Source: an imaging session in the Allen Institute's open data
# One cell in twenty takes nearly all the excitation from local bursts in motor cortex

When a few neighbouring excitatory neurons in the upper layers of this mouse's motor cortex were made to fire a burst, the excitatory cells around them did not join in. Beyond the reach of the light, the typical cell fell briefly quieter. Nearly all the visible excitation went to the same small set of cells, 31 of the 601 recorded, and each of these answered to bursts at several or many places, up to a few hundred micrometres away.

I call these cells followers. They respond late, their recruitment partly predicts how deeply the rest of the network is suppressed, and when left alone they fire together across the whole field. They behave like somatostatin-expressing inhibitory interneurons, although no marker confirms this. The session was designed to catch a circuit changing as a mouse learned. The mouse did not improve, and what emerged instead is a clear and stable picture of what looks like the cortex's local brake.

## The circuit and the experiment

Layer 2/3 of motor cortex consists mostly of excitatory pyramidal neurons, which contact one another and several kinds of inhibitory interneuron. Whether one cell's activity spreads or is stamped out depends on which of those contacts succeed in making their targets fire.

The mouse was a nine-month-old female in her 27th session, with a field of view new to the task. Cells 155 µm deep in primary motor cortex were imaged 58 times a second. The light-gated channel ChRmine was expressed genetically in the Vglut2 lineage of excitatory neurons. The calcium indicator GCaMP8s, in a form confined to cell bodies, was delivered by a virus that labels neurons of all types, on top of a second indicator carried by the transgene. Light should therefore drive excitatory cells, while both excitatory and inhibitory cells can report the result. Silent cells are largely missing from the counts.

A laser visited 100 chosen cells one at a time, giving a 92 ms pulse every 0.63 s, about 20 times per cell. This mapping was done before and after a 17-minute task, with a few minutes of rest on either side of the task. In the task, the activity of one "conditioned" neuron moved a water spout towards the mouse, which had ten seconds after a tone to bring it within reach.

The pulses were effective. Of the 100 targets, 96 responded in both mapping blocks, with a median rise of about 240% over resting fluorescence. A pulse also activated, on average, 1.3 recorded neighbours within 30 µm, and presumably others above and below the imaged plane. Each stimulation site is thus a handful of cells centred on one. I set distances from the size of the cell bodies; the microscope's nominal scale, which makes cells implausibly wide, would stretch them 1.8-fold.

## Thirty-one cells receive almost all the excitation

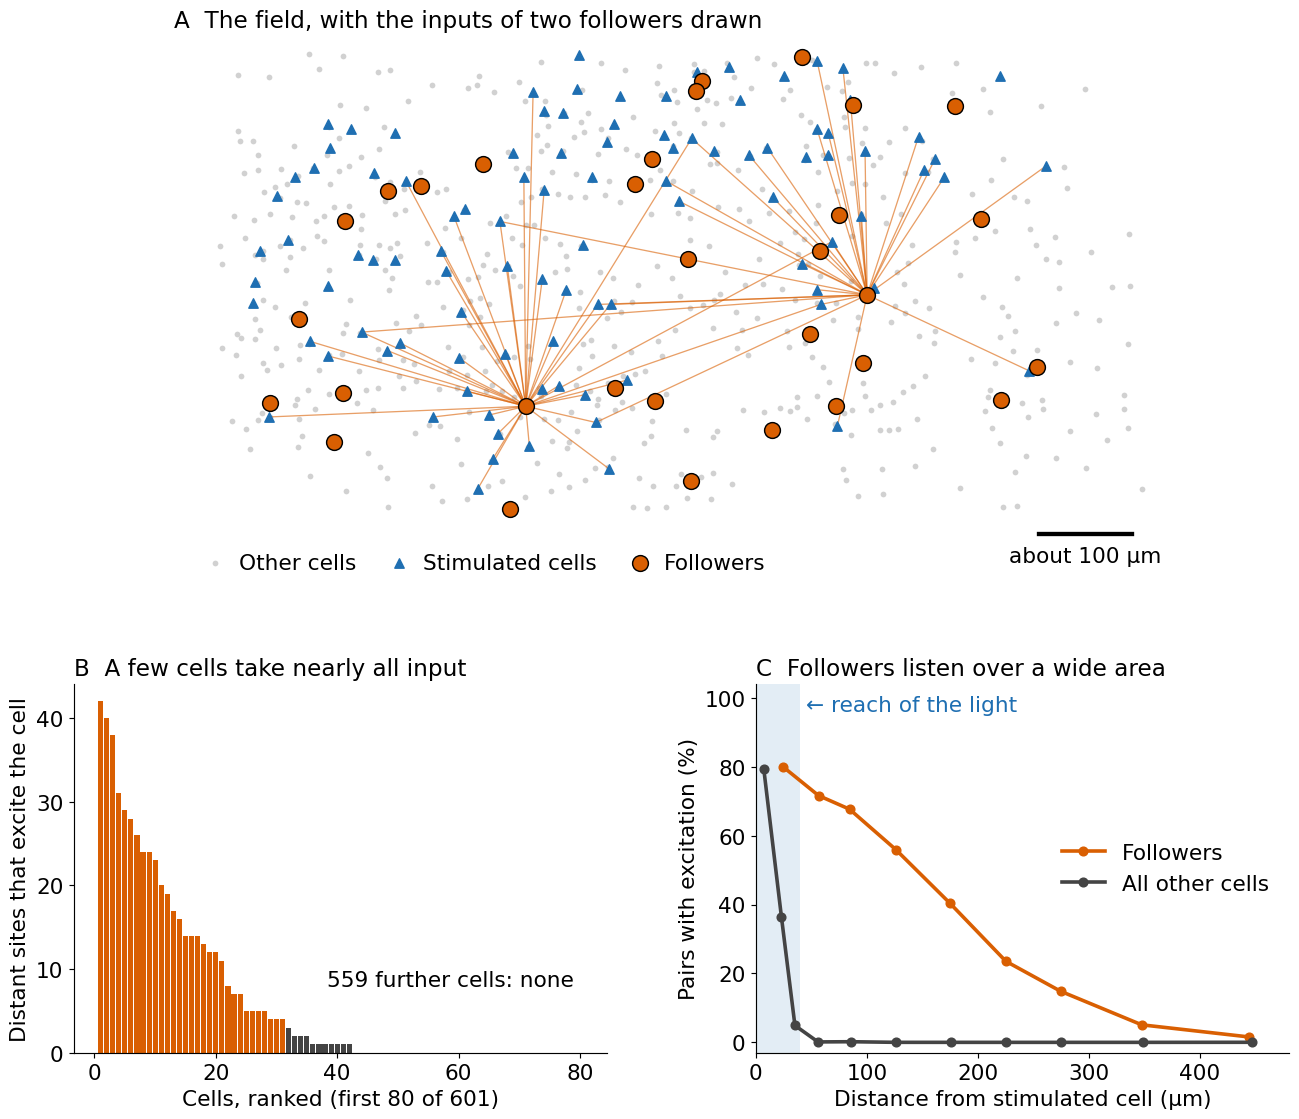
Direct activation by light faded out by about 40 µm. Beyond that distance there were some 59,000 pairings of a site with a recorded cell, and 537 of them showed excitation in both mapping blocks, where noise would produce about six and shuffling the sites about 90. Of those 537 links, 521 (97%) ended on the 31 followers, defined as cells excited from at least four distant sites. The median follower answered 14 sites and the most receptive answered 42. In contrast, 559 cells answered none.

Between 40 and 200 µm from a site, followers were excited in 54% of pairings and all other cells in 0.06%. For followers the share fell gradually, from 69% within 100 µm to 19% at 200–300 µm and 5% at 300–400 µm. A typical link raised the follower's fluorescence by 46%. Seen from the sending side, 95 of the 100 sites recruited at least one follower, and the median site recruited five in this one thin plane.

The most telling comparison is with cells known to be excitable by the laser, and so presumably excitatory. Among 69 strongly driven targets, not one was reproducibly excited from another, distant site, in 6,744 opportunities.

The split is not a product of how the cells were chosen. Followers picked from the first block alone were nearly the same cells (30 of 31), and they took 88% of the distant responses in the second block. Nor were they simply the easiest cells to see: 157 other cells with signals at least as clean as the median follower's had four links between them. The responses belonged to the cell bodies, with almost nothing in the surrounding background.

Calcium imaging reports spikes and misses small synaptic potentials. Pyramidal cells here are surely connected to each other, but a burst in a few of them is rarely enough to make another one fire detectably. It is routinely enough for a follower.

## Followers answer late, as if their input had to build up

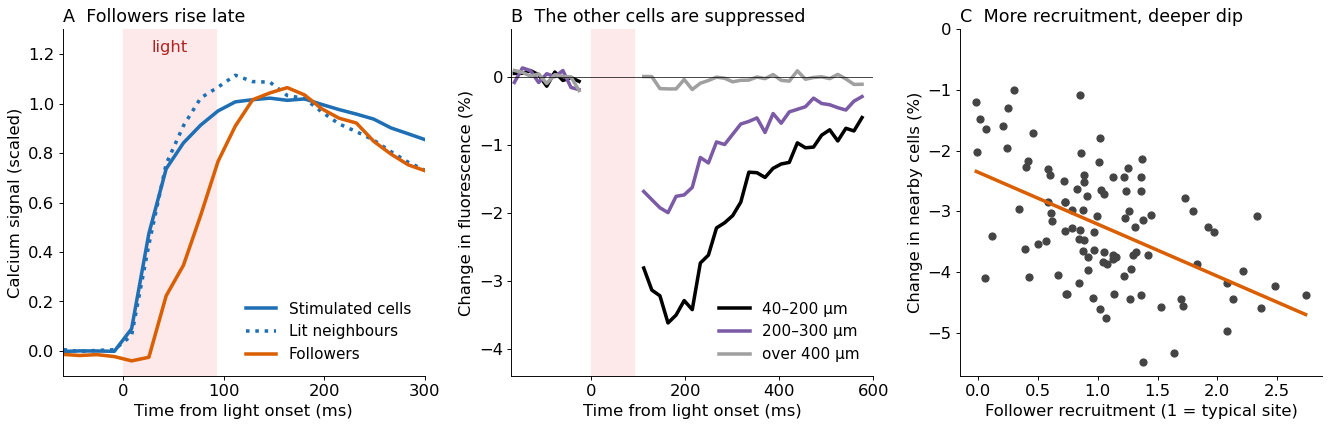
Stimulated cells reached half of their response about 27 ms after the light came on. Followers took about 71 ms, and did most of their rising in the second half of the pulse and just after it. Weak activation alone does not explain the lag, because neighbours caught by the edge of the beam reached half of their smaller responses in 30 ms. The delay, together with the long reach, argues against stray light striking the followers' dendrites.

A lag of some 45 ms is far longer than one synapse needs. It suits a synapse that starts weak and strengthens with each spike. Such facilitation is the known signature of pyramidal input to somatostatin interneurons. In slices of mouse somatosensory cortex, the fifth spike of a 100 Hz train produces a response about twenty times that of the first, and a train in a single pyramidal cell can inhibit its neighbours after about 55 ms (Marchionni and colleagues, Journal of Neuroscience, 2022). That the followers are these interneurons is my inference. Slower calcium handling in the followers could account for part of their lag.

A link cannot be assigned to the one cell aimed at. Sites whose target gave a larger calcium signal did not recruit followers more strongly. And when a target fired on its own, its mapped followers rose no more than other followers in the area. Most natural events were only about half the size of evoked ones, but even those of nearly equal size raised the mapped followers by just 5%, against 60% with the laser. These events built up more slowly, so their spikes may be too spread out for a facilitating synapse. Alternatively, the followers may depend on the several cells that each pulse drives together.

## The rest of the neighbourhood goes quiet

Cells other than followers dimmed slightly after a pulse. At 40–200 µm their fluorescence fell by 3.3% on average in the period 120–240 ms after light onset, and recovered over about half a second. The dip was 1.7% at 200–300 µm and absent beyond 400 µm. All 100 sites produced it. Among 537 cells with enough near and far pulses to compare, 191 were individually suppressed and four showed the opposite effect.

The dip behaves like a loss of spikes. Compared with distant pulses, it was 2–3% in cells that had been quiet just beforehand and 15–20% in cells caught during strong activity. It was equally large without any correction for background fluorescence, the background itself barely changed on average, and its size was unrelated to the amount of stray light a site produced. That even quiet cells dimmed suggests that many of them fire at a low, steady rate.

Suppression covered much the same territory as follower recruitment, and the two varied together. After allowing for distance, sites that recruited followers more strongly suppressed their surroundings more deeply (rank correlation 0.47 across 100 sites). The relation held, more weakly, when recruitment was measured in one block and suppression in the other (0.43 and 0.27).

The simplest account is a loop from pyramidal cell to follower to many pyramidal cells. The followers in view cannot be the whole of it, however. Sites that barely recruited them still produced a dip of roughly 2%, and the dip was already well developed when the light went off. Followers in other planes could contribute, as could fast-spiking interneurons, whose spikes give small calcium signals.

Suppressive surrounds around single stimulated neurons are known from auditory and parietal cortex (Khoury, Ferrone and Runyan, Journal of Neuroscience, 2025). What stands out here is how cleanly the two signs separate by cell. Averaged over all cells, the dip at 40–200 µm is only about 1% or less, because large excitation in a few cancels most of the slight suppression in hundreds.

## Each follower samples its own set of neighbours

Followers pool widely, but they do not pool everything alike. A follower's response fell to half at about 150 µm, and distance accounted for 58% of the variation in its responses across sites. Much of the remainder was reproducible. After allowing for both distance and the overall strength of each site, the preferences of particular followers for particular sites still agreed between the two blocks, with a correlation of 0.62.

This small group therefore carries a good record of where a burst happened. From a single pulse in the second block, the 31 followers identified which of the 100 sites had been stimulated 42% of the time, using only patterns learned in the first block. Chance is 1%. Ten followers reached 16% and twenty reached 30%. The figure stayed at 39% for sites with no follower within reach of the light. A much larger group of 275 other cells, all away from the beam, managed only 3%.

Overlapping input fields with uneven synaptic strengths would produce this. If followers are inhibitory, the brake is applied locally, by a somewhat different team for each source of excitation.

## Left alone, followers act as one group

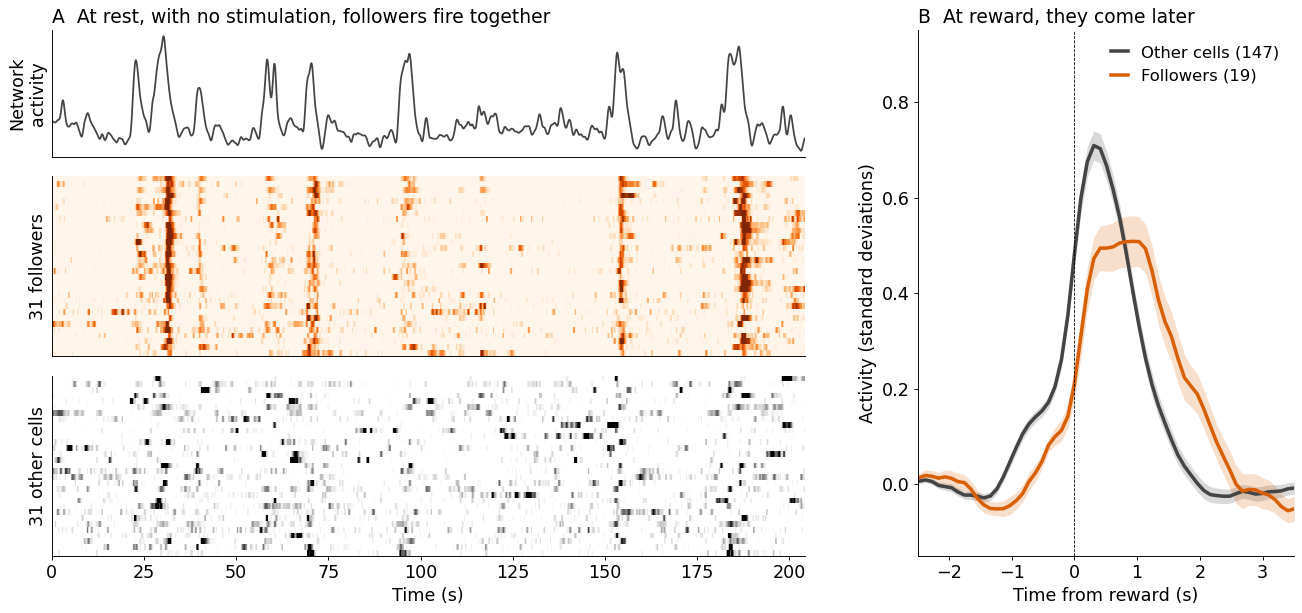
The followers were identified only by their responses to the laser, yet they also stood apart when it was off. At rest, the activity of two followers had a mean correlation of 0.32, against 0.04 for pairs of other cells with equally clean signals. The figure was still 0.31 for followers more than 400 µm apart, which share almost no stimulation sites. Removing the fluctuations common to the whole network left 0.26 among followers and nothing among the comparison cells, so followers do more than echo the network or the motion of the image.

The network as a whole went through bouts of activity lasting two to four seconds. These came about twice a minute in the first mapping block, nearly four times a minute in the task, and less than once a minute in the last 18 minutes of the session. They probably accompany body movements, which I could not check. At rest the followers joined these bouts late, trailing the network by 0.7–1.1 s.

The same order appeared at reward. Around the time the spout arrived and the mouse began to lick, 28% of all cells increased their activity and 5% decreased it, whereas only 8% were excited at the start of a trial. This signal, which may reflect licking as much as water, was widespread but noisy: ten random cells told reward from the preceding seconds 67% of the time, a hundred cells 81%, and all cells 91%, against a chance level of 50%. Nineteen of the 31 followers were excited at reward, and none was suppressed. They peaked at a median of 0.8 s after reward, compared with 0.4 s for the other excited cells.

Somatostatin interneurons are known to be strongly coordinated with one another, so this is a separate line of support for the followers' identity. Their lateness here is roughly ten to twenty times their lag after a pulse, and need not have the same cause. Their synchrony over long distances suggests that they also share some input from outside the local circuit, perhaps a neuromodulatory one tied to arousal, which was not measured. That they help to end each bout is a guess.

## The conditioned neuron moved the spout, but the mouse did not improve

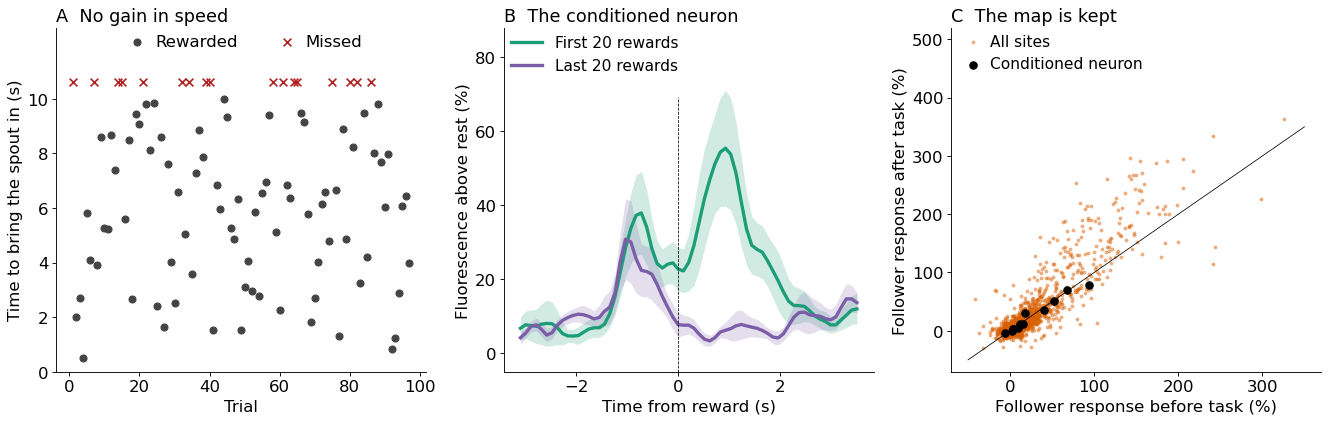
The conditioned neuron was clearly in control. Its activity predicted the spout's steps 0.6 s later with a correlation of 0.60, while no other cell exceeded 0.20. Mice in this task usually raise that neuron's activity within tens of trials (Daie and colleagues, bioRxiv preprint, 2026). This mouse did not. She earned 80 rewards in 97 trials, succeeding on 81% in the first half and 84% in the second, with median times of 6.0 and 5.9 s. The neuron's mean activity in the task was almost identical to its activity at rest before and after.

The task may have asked too little. A large burst did pay: all 22 trials in which the neuron rose more than 60% above rest were rewarded, in a median of 3.0 s. But 32 of the 80 rewards came with no rise above 30%. On those trials the spout crept in on small fluctuations and arrived in a median of 7.7 s. Waiting usually worked.

One thing about the neuron did change. Early on its average activity had two peaks, one before reward, which moved the spout, and another about a second after reward, which earned nothing. The second response fell from 46% above rest over the first 20 rewards to 6% over the last 20, appearing clearly on half of the early trials and only one of the late ones. The first barely changed, going from 28% to 23%. The cell had not faded from view, since its response to the laser was 275% before the task and 261% afterwards. Nor was the decline general, as the typical reward-excited cell showed no trend.

Licking after each reward fell over the same period, from about 11 licks to 8. The lost response may therefore reflect waning thirst, or a movement that the mouse stopped making. It could also have been trained away, because in this protocol continued activity in the neuron delays the next trial. This session cannot separate these explanations.

## The map holds through the session

The followers held up under repeated use. A follower driven by one pulse responded about as strongly to another effective pulse 0.63 s later. Successive pulses always hit different sites, so this says little about fatigue at individual synapses. Over the 21 minutes of the first block, follower responses barely changed. In the second block they declined by about 12%, and the stimulated cells lost nearly as much, which points to the drive or the imaging and away from the synapses.

The pattern of links also survived the task. Across 1,324 pairings of a site with a follower 40–300 µm away, responses before and after correlated at 0.89. For the best-connected followers, input patterns agreed about as well across the task (0.85–0.91) as between the two halves of one block (0.88–0.93). The conditioned neuron's site drove four followers, and the change in its influence was unremarkable among the sites.

Responses were typically about 15% larger after the task, and in a few followers they roughly doubled. This looks like plasticity but probably is not. The directly stimulated cells gained as much, and in both groups the gain tracked changes in each cell's resting brightness (rank correlations of 0.7–0.8), as a small drift in focus would cause. Daie and colleagues report that connectivity in this layer does change when mice learn the task. A stable map in a mouse that did not improve is compatible with their result, although it does not test it.

## What to take from one session

In this mouse, a burst in a few layer 2/3 excitatory cells made about five cells of a distinct, sparse class fire within the imaged plane, and slightly quietened the other cells for roughly 300 µm around and for half a second. The delay, reach and mutual synchrony of that class all fit what other work has established for somatostatin interneurons. Proof would require labelling the followers, then silencing them to see whether the suppression weakens. Natural bursts in single cells did not visibly recruit them, so whether a neuron that is being trained to burst meets this brake remains open.

